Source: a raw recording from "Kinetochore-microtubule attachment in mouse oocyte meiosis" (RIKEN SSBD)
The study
The authors ask how the stability of kinetochore-microtubule attachments is regulated in space and time during meiosis I in mouse oocytes, and how it relates to the stretching of bivalents (paired homologous chromosomes) and to kinases and phosphatases near kinetochores.

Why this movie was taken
It is one of several similar recordings of oocytes expressing two kinetochore markers, probably made to follow inner and outer kinetochore positions; it was not chosen for what it shows. The folder name says the first 5 h of meiosis I, but the stage at the first frame is not recorded. 'Nuf' in the file name is unexplained, and no treatment is stated. Left: Hec1-mEGFP (green, outer kinetochore) and tdTomato-CENP-C (magenta, inner kinetochore), a confocal maximum projection of 17 planes 1.5 µm apart, so depth is lost. Right: transmitted light, middle plane only. Sixteen frames, about 19.5 min apart, 0 to 292.1 min; two are missing and black. Field 27 µm. Smoothed, gamma 0.8, fixed contrast per channel; a weak channel may show mostly background; bleaching uncorrected. Whole-field jumps are probably microscope re-centring.

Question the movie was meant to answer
How do the signals and positions of the inner and outer kinetochore markers change, if at all, over these five hours?

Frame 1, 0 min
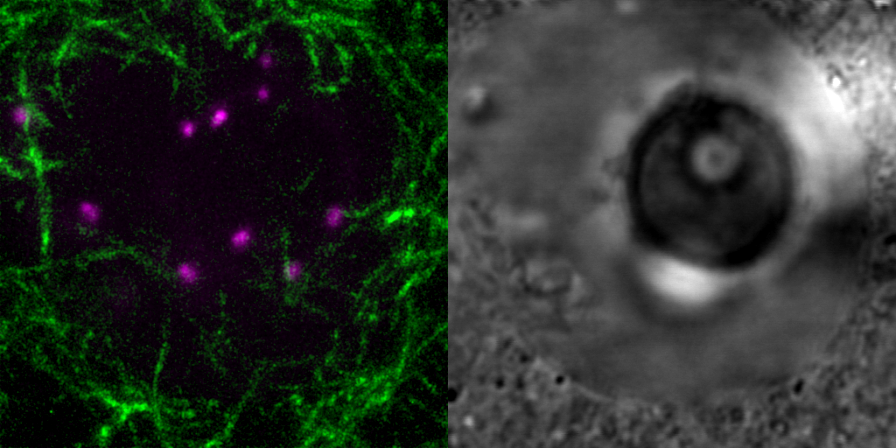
This is a mouse oocyte at the start of meiosis I, and it still has its germinal vesicle: a smooth nucleus enclosing a large nucleolus and bordered by granular cytoplasm. It therefore appears to be in prophase I, before nuclear envelope breakdown. The 20 bivalents are expected to condense after breakdown, become captured by an acentrosomal spindle and stretch as homologous kinetochores are pulled apart. CENP-C marks the inner kinetochore at the centromere. Hec1, part of the Ndc80 complex with Nuf2, forms the outer layer that grips microtubules. The recording can test when Hec1 joins CENP-C and how the paired layers then move.

At present the two layers are separate. CENP-C forms ten nuclear foci, far fewer than the 40 sister-kinetochore pairs expected, so many centromeres are probably clustered. Several foci project around the nucleolar rim, as is common in fully grown oocytes. Hec1-mEGFP shows no comparable foci, at most a trace at some centromeres; instead it labels filaments around the nucleus and is largely excluded from its interior. Endogenous Hec1 in mouse oocytes is also mostly outside the germinal vesicle at this stage (PMC3659288). The filaments are probably cytoplasmic microtubules bound by expressed Hec1, perhaps together with Nuf2 if "Nuf" means that. Strands crossing the nuclear area may lie above or below it, because depth is projected.

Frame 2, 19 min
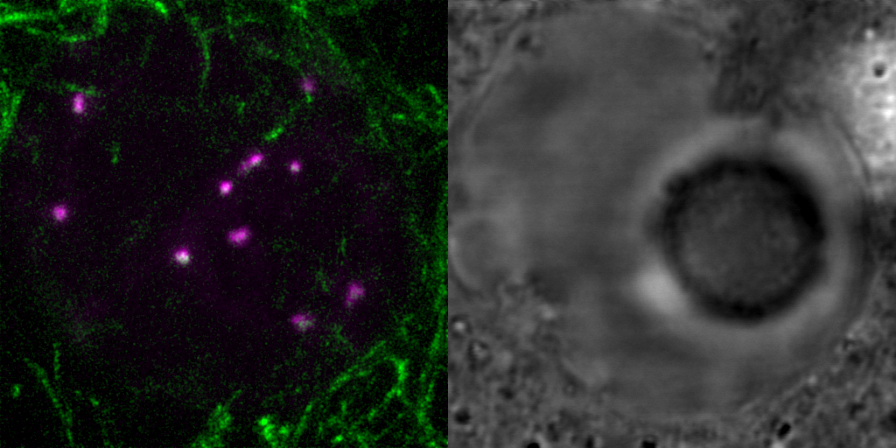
The oocyte is still in prophase I, yet its centromeres have already begun to acquire Hec1 before the nuclear envelope breaks down. Hec1 now rises above its surroundings at nearly all of the ten CENP-C foci, most strongly at one beside the nucleolus and clearly at several farther out; at 0 min it was barely detectable there. The nucleus still has a granule-free interior and a large nucleolus, and diffuse Hec1 inside it has not visibly increased. A small amount of Hec1 has therefore probably entered and bound centromeres directly, without bulk mixing of the nuclear and cytoplasmic pools. In other mouse oocytes, Hec1 was seen clearly at inner kinetochores only after breakdown (PMC3659288), so this early loading may reflect the expressed protein or a nucleus very close to breakdown. A filament projecting across the nucleus passes near a few foci and may add to their signal, but most foci have no filament beside them.

Centromeres remain clustered in about ten foci. The foci have rearranged too much to be matched one to one by any shared shift, so the projected nucleus or its centromeres moved or turned in depth as well as sideways. Most Hec1 filaments still surround the nucleus without filling it, so microtubules have probably not yet gained access to the chromosomes.

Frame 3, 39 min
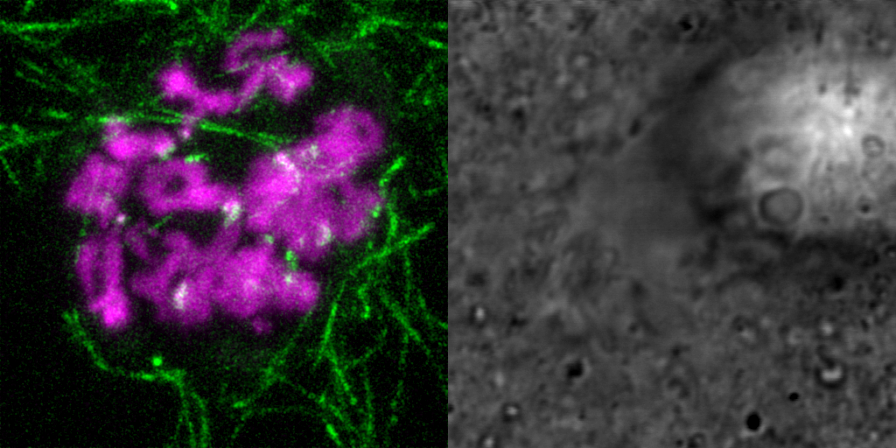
The nuclear envelope has broken down during this interval, and the oocyte has entered meiosis I. The smooth nucleus and large nucleolus have gone, and the chromosomes form a loose cluster about 19 µm across. They have condensed into thick rods and loops, some with central holes, as expected of bivalents joined by crossovers.

The tdTomato-CENP-C signal now coats whole chromosomes, hiding most centromeric foci. Excess CENP-C probably binds chromatin once cytoplasmic and nuclear pools mix, so this signal no longer reports inner kinetochores cleanly.

Hec1 forms several bright patches on the chromosomes, some at the ends of bivalents. This strengthens the earlier suggestion of outer-kinetochore assembly, although many chromosomes lack a clear patch and centromeres may still be clustered. Hec1-labelled filaments surround the mass, and one bundle crosses a gap between chromosomes. Microtubules can probably now reach kinetochores, but projection could create that crossing, and no spindle or aligned pairs show organised pulling yet.

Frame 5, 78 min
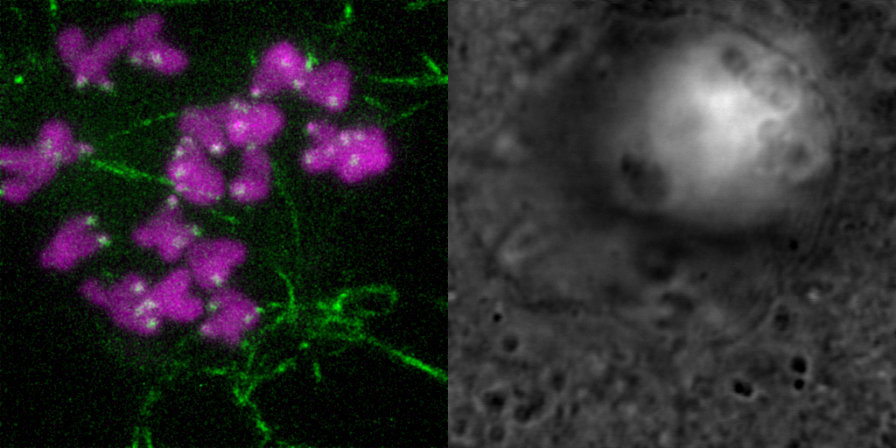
The bivalents have compacted and separated, and most now carry their own outer kinetochores. The rods and loops have become short, smooth-edged bodies, probably through condensin-driven compaction. Hec1's few irregular patches have resolved into dozens of small foci, with at least one on nearly every chromosome and often two or more. Hec1 loading, which had already begun at clustered centromeres before envelope breakdown, has thus reached individual kinetochores, and the centromere clusters appear to have dispersed. CENP-C is concentrated beneath several foci, but its chromatin coat still obscures the inner layer.

The chromosomes have spread over at least 23 µm, with one group cut off by the field edge. Hec1-labelled filaments cover about a third of the area they did at 39 min, although some now run between chromosomes and a tangle lies to one side. A few chromosomes taper to a Hec1-tipped point, one beside a filament, hinting at early, perhaps lateral, microtubule contact. The foci still face many directions, and no bipolar spindle or common stretching axis is visible.

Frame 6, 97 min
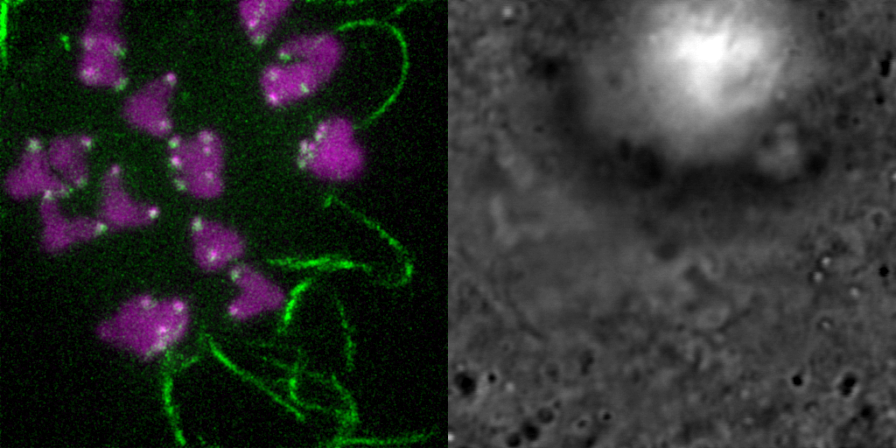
The bivalents have come apart into individual bodies, but their kinetochores do not yet share an orientation. Hec1 marks discrete points at their margins and corners, with CENP-C concentrated beneath several, and a typical focus is about a fifth brighter than at 78 min, so outer kinetochores are probably still gaining Hec1. Kinetochores toward the edge of the group face its centre about as often as they face away. Two bivalents carry Hec1 at two corners about 3 µm apart, perhaps the centromeres of the two homologs. These sites diverge at an angle rather than facing opposite ways, and neighbouring bivalents share no axis, so the tapering probably reflects chromosome shape more than bipolar tension. Fewer chromosomes are in view, because some are cut off or have probably left the imaged volume.

Hec1-labelled filaments have largely gone from between the chromosomes and form thick, curved bundles to one side, two of them ending near a bivalent at the edge of the group. That weakens the earlier hint of microtubule contact. In other mouse oocytes an apolar, spherical spindle assembles early in prometaphase (PMC12457643). This movie cannot show whether one has formed, because tubulin is not labelled; faint diffuse Hec1 among the bivalents could mark such a region or be soluble protein.

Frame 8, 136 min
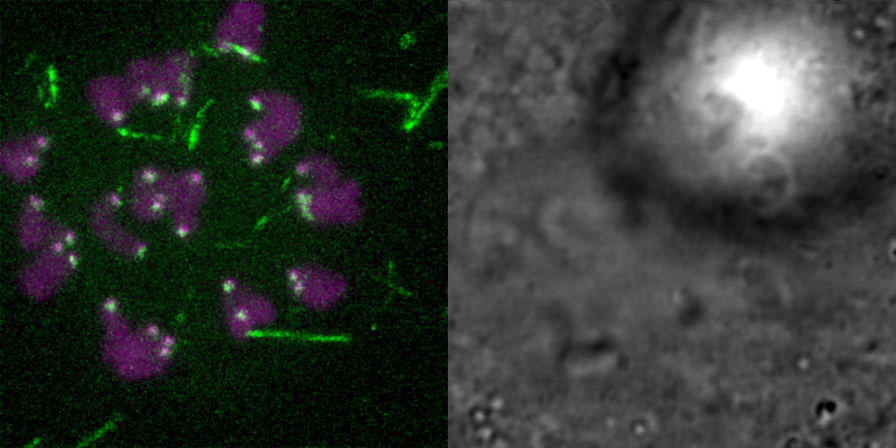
The bivalents now look arranged around a shared centre, with their kinetochores turned inward and their arms outward. Nearly nine in ten kinetochores in the outer half of the group face the centre, against about half at 97 min, a pattern already emerging at 117 min. Faint diffuse Hec1 fills a region about 20 µm across that contains them. In other mouse oocytes, bivalents at this stage move along the surface of a spherical spindle to form a prometaphase belt (PMC12457643), probably because kinetochores engage the microtubules while chromosome-arm motors push outward. A similar microtubule ball is likely here; still, the haze could simply be soluble Hec1. A typical Hec1 focus is now about half again as bright as at 78 min, so outer kinetochores have continued to load.

The long, curved Hec1 bundles have given way to mostly short, straight ones, yet the area they cover has fallen only slightly, so breakage or movement through the imaged volume is more likely than wholesale disassembly. One ends at a bivalent away from its foci, so it need not be attached to a kinetochore. CENP-C's chromatin coat has dimmed while its centromeric spots keep their strength above it, which favours release from the arms over bleaching alone. One thin, curved bivalent has foci at both ends about 3.5 µm apart, but no common stretching axis is visible.

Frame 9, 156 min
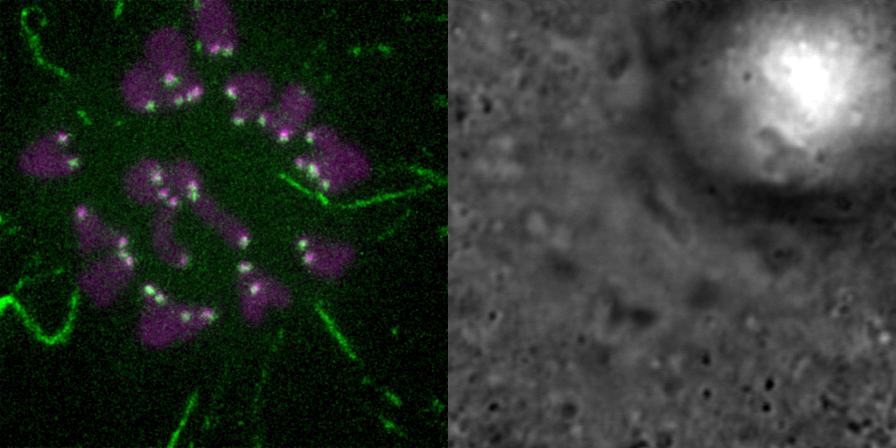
The bivalents have settled into a clearer ring, with kinetochores on the inside and arms outside, supporting a prometaphase belt around a microtubule mass. Hec1 foci now line an inner rim about 14 µm across, and faint Hec1 still fills the centre. One lower bivalent holds two close pairs of foci along its inner edge, about 2.6 µm apart. These are probably its two homologs, each with resolved sister kinetochores, both facing the same mass rather than opposite poles.

Two central bivalents have become thin rods, each ending in a focus about 4 µm from the central cluster. This may be the first stretching by kinetochore pulling, but overlapping bodies could exaggerate their length, and their axes are not parallel to each other. CENP-C still underlies Hec1, so the two layers keep their association, and Hec1 foci are no brighter than at 136 min, so loading may be near its limit.

Long, curved Hec1 bundles lie outside the ring again, consistent with bundles moving in and out of the imaged volume.

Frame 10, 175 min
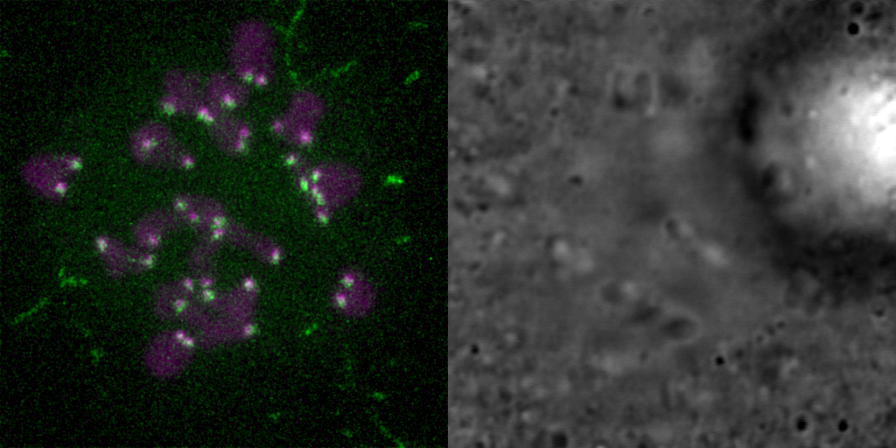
The bivalents are still in a belt-like arrangement, and there is no sign yet of biorientation along a common spindle axis. Many outer bivalents still have kinetochores inward and arms outward, so the suspected microtubule mass probably persists. The order is looser than at 156 min: only about six in ten outer kinetochores now face the centre, the inner group has shifted toward one side of the ring and crowds the bivalents there, and one of these carries two foci on an outer edge.

A thin bivalent still extends about 4 µm from the central cluster to a Hec1-tipped end. Another now has foci at both ends, about 3 µm apart. This modestly strengthens the case for early kinetochore pulling, but as a set the pairs show no more shared direction than chance, and overlap remains possible, so attachments may be transient or one-sided.

Hec1 and CENP-C still coincide at most foci, without a resolvable increase in layer separation. Cytoplasmic Hec1 bundles have dropped sharply, to about a sixth of the area they covered at 156 min, leaving a few short pieces. Disassembly is likely, although some may have left the imaged volume.

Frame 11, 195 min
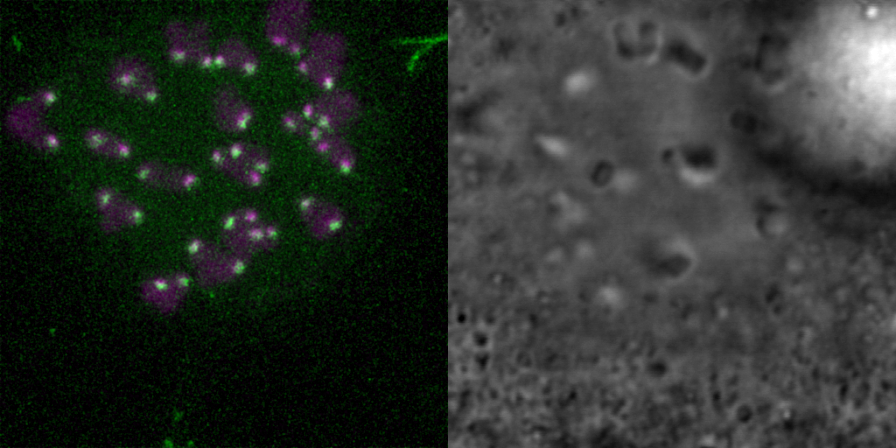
The bivalents are beginning to orient along a shared direction, probably because the microtubule mass inside them is becoming bipolar. The crowded inner group has opened out, and many chromosomes now carry a Hec1 focus at each end or shoulder, most about 1.3–2.9 µm apart. Roughly two thirds of these pairs lie within 25° of one axis, whereas at 175 min their directions were no more alike than chance.

Biorientation is still incomplete. One bivalent at the outer edge lies about 60° off this trend, with both kinetochores facing inward, and the 4 µm rod is no longer evident, so that stretch may have been transient or due to overlap. Most pairs are no wider than before, so steady tension is not established.

Diffuse Hec1 fills the granule-free zone around the chromosomes, about 20 by 18 µm and only slightly longer than wide. This is consistent with a spindle region excluding organelles and not yet much elongated, though it could be soluble protein. CENP-C still underlies Hec1 without a clear change in layer separation.

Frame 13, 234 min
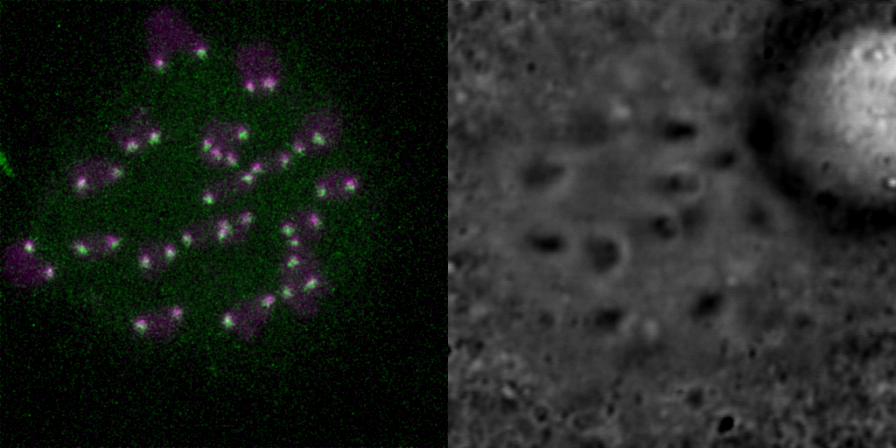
The shared axis of the bivalents has turned by about 45°, and most now lie nearly parallel to it, which strengthens the case that the microtubules among them form a bipolar array. About five in six pairs of Hec1 foci lie within 25° of one tilted axis, and several inner bivalents run almost end to end. The misaligned bivalent at the outer edge seems to have turned and swung round in the same sense, so the array may have rotated as a unit. A missing frame leaves the path unseen, however, and individual bivalents turning onto a newly defined axis would look similar.

Alignment still outpaces congression and stretching. Homologous kinetochore pairs remain about 1.2–2.8 µm apart, with no widening, and bivalents are scattered along the axis rather than gathered at an equator. The misaligned one stays at a steep angle to the rest, with both kinetochores facing inward, and others at the margin keep their arms outward. Many attachments are therefore probably weak, lateral or one-sided.

CENP-C still underlies Hec1 at most foci, without a convincing change in layer separation.

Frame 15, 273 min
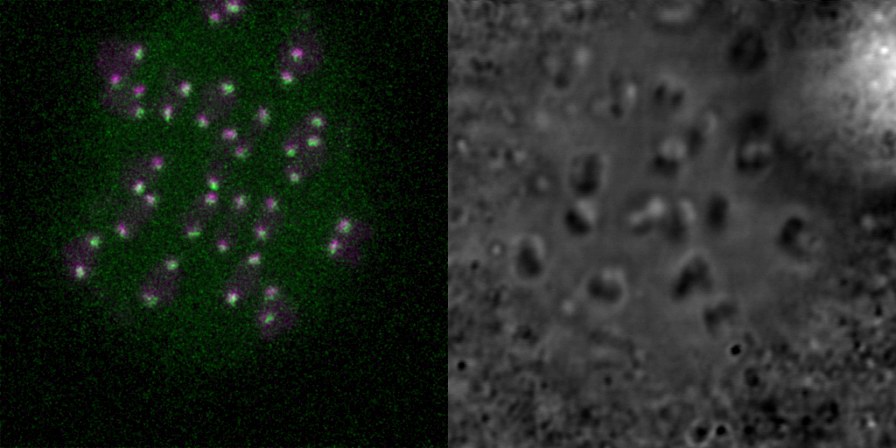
The bivalents have turned together again, by about 30–40°, while staying nearly parallel to one another, as expected if a shared bipolar microtubule array holds them. Their pairs of Hec1 foci kept much the same tilt until 253 min and then swung to a steeper angle by 273 min, so the turn came mainly in the last interval. The set of kinetochores as a whole swung with them, so this is a turn of the array and not only of single bivalents. A large bright body in the cytoplasm beside the array kept the same direction from it, which favours rotation of the spindle within the cytoplasm over rolling of the whole oocyte in the image plane.

Individual alignment has also improved. The outermost bivalent, probably the one previously misaligned, had changed its tilt by 253 min and now lies nearly parallel to its neighbours. Other bivalents at the margins still point their arms outward.

Attachments still seem not to generate strong, sustained tension: probable homologous kinetochores remain about 1.3–2.7 µm apart, and no compact metaphase plate has formed. CENP-C's chromatin coat is fainter, yet its foci persist with Hec1, without consistent layer separation.

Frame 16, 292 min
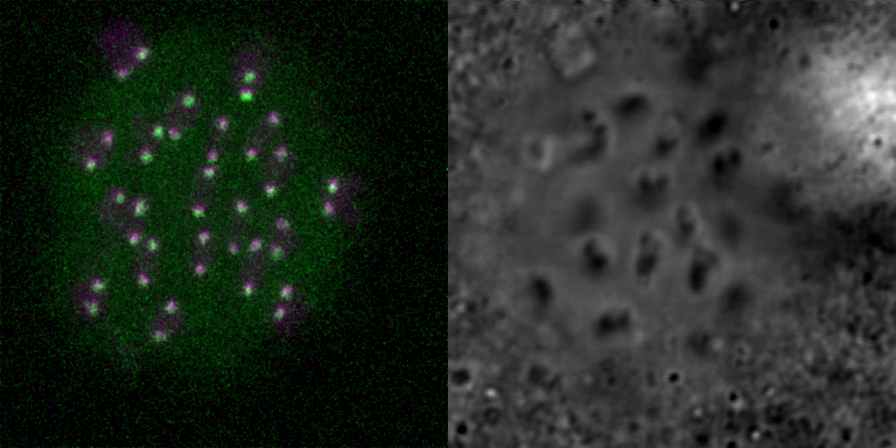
The bivalents have turned together by a further 12–18°, in the same direction as before, as one array probably held by shared microtubules. Bivalents at opposite edges swung to opposite sides of the centre, and most Hec1 pairs steepened by a similar angle. The bright cytoplasmic body beside them did not follow, which again favours spindle rotation within the oocyte over whole-cell rolling.

About 19 probable homologous pairs can now be distinguished, close to the expected 20 bivalents, and nearly all are parallel. Their kinetochores nevertheless remain only about 1.1–2.8 µm apart, and they are spread as widely along the shared axis, over about 16 µm, as across it, so there is no plate. Several at the margin keep their arms outward. Alignment has therefore outrun congression and stretching. The diffuse Hec1 zone that holds the bivalents is still nearly round, about 19 by 17 µm. In other mouse oocytes, elongation of an initially spherical spindle is what stretches bivalents (PMC12457643), and the meiosis I spindle becomes bipolar slowly, over 4–6 h (PMC7253481). This oocyte broke down its nuclear envelope a little over 4 h ago, so its spindle has probably sorted an axis but not yet elongated enough to pull homologs apart; unstable attachments could contribute.

CENP-C foci persist with Hec1, without consistent layer separation. Over the movie, Hec1 joined the centromeres and the paired kinetochores became aligned, but sustained stretching was not established.

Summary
In meiosis I, each kinetochore builds a microtubule-binding Hec1 layer on a CENP-C base. The two homologous kinetochores of a bivalent must then attach to opposite poles of a spindle made without centrosomes. At 0 min this oocyte was in prophase, with ten clustered centromere foci and Hec1 almost only on filaments in the surrounding cytoplasm. By 19 min, with the nucleus still present, Hec1 had appeared at nearly all of these foci. The nuclear envelope broke down between 19 and 39 min, and by 78 min compact bivalents carried many separate Hec1 foci, which brightened until about 136 min and then held steady.

By 136–156 min the bivalents formed a ring with kinetochores inward and arms outward, probably around a microtubule mass. Between 175 and 195 min homologous kinetochores began to share a direction, and by 234 min most bivalents were nearly parallel, implying a bipolar array. They stayed so to 292 min while the array turned. They did not gather into a plate, and no sustained stretching appeared, probably because the spindle had not yet elongated.

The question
The movie answers this partly. Hec1 clearly changed from cytoplasmic filaments (0 min) to weak foci on clustered centromeres (19 min) and then to individual kinetochores on CENP-C (78 min onward). CENP-C began as centromeric foci, coated whole chromosomes at 39–78 min, then stood out again as foci as the coat faded (156–292 min). From 78 to 292 min the coat fell to about a third while the foci above it kept nearly the same strength. Positions changed from clustered to dispersed, then inward-facing (136–156 min) and aligned (195–292 min). Homologous pairs showed no widening, with a typical separation near 2 µm from 195 min and a range of about 1.1–2.8 µm at 292 min, though projection can shorten these distances. Separation between the two layers showed no trend: Hec1 lay on average less than 0.05 µm outside CENP-C from 195 min, below the resolution of the image. One oocyte with missing frames cannot establish timing generally. In other recordings of the series, two oocytes also reached 273–292 min without stretching, while a third lost its nucleus later and was still crowded.

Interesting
1. Hec1 filaments surrounded the nucleus, later formed thick bundles outside the bivalents, and collapsed between 156 and 175 min to about a sixth of their area; almost none remained by 234 min. Expressed Hec1 may decorate or bundle cytoplasmic microtubules. I am moderately sure of microtubules but unsure of bundling. Another oocyte of the series kept its bundles to the end while its bivalents separated and spread normally, so losing them is probably not required. Test with tubulin labelling, nocodazole, and a Hec1 mutant that cannot bind microtubules at varied doses.

2. CENP-C coated chromosome arms after envelope breakdown, then faded while its foci kept their strength. Bleaching alone should have dimmed both, so release from the arms is likely, unless the foci are refilled. Excess CENP-C may bind chromatin weakly and exchange faster than the centromeric pool. Test with photobleaching recovery, reduced expression, fewer exposures and staining of untagged oocytes.

3. The common axis of the bivalents turned by about 45° between 195 and 234 min and by about another 45° from 253 to 292 min, while marginal bivalents kept their arms outward and a bright body in the nearby cytoplasm stayed in place. Spindle rotation could therefore occur before congression and stable attachment. I am confident of the turn from 253 min as a movement of the whole array, less so of the earlier one and of what drives it. Test with tubulin and cortical markers, then disrupt actin or spindle motors.

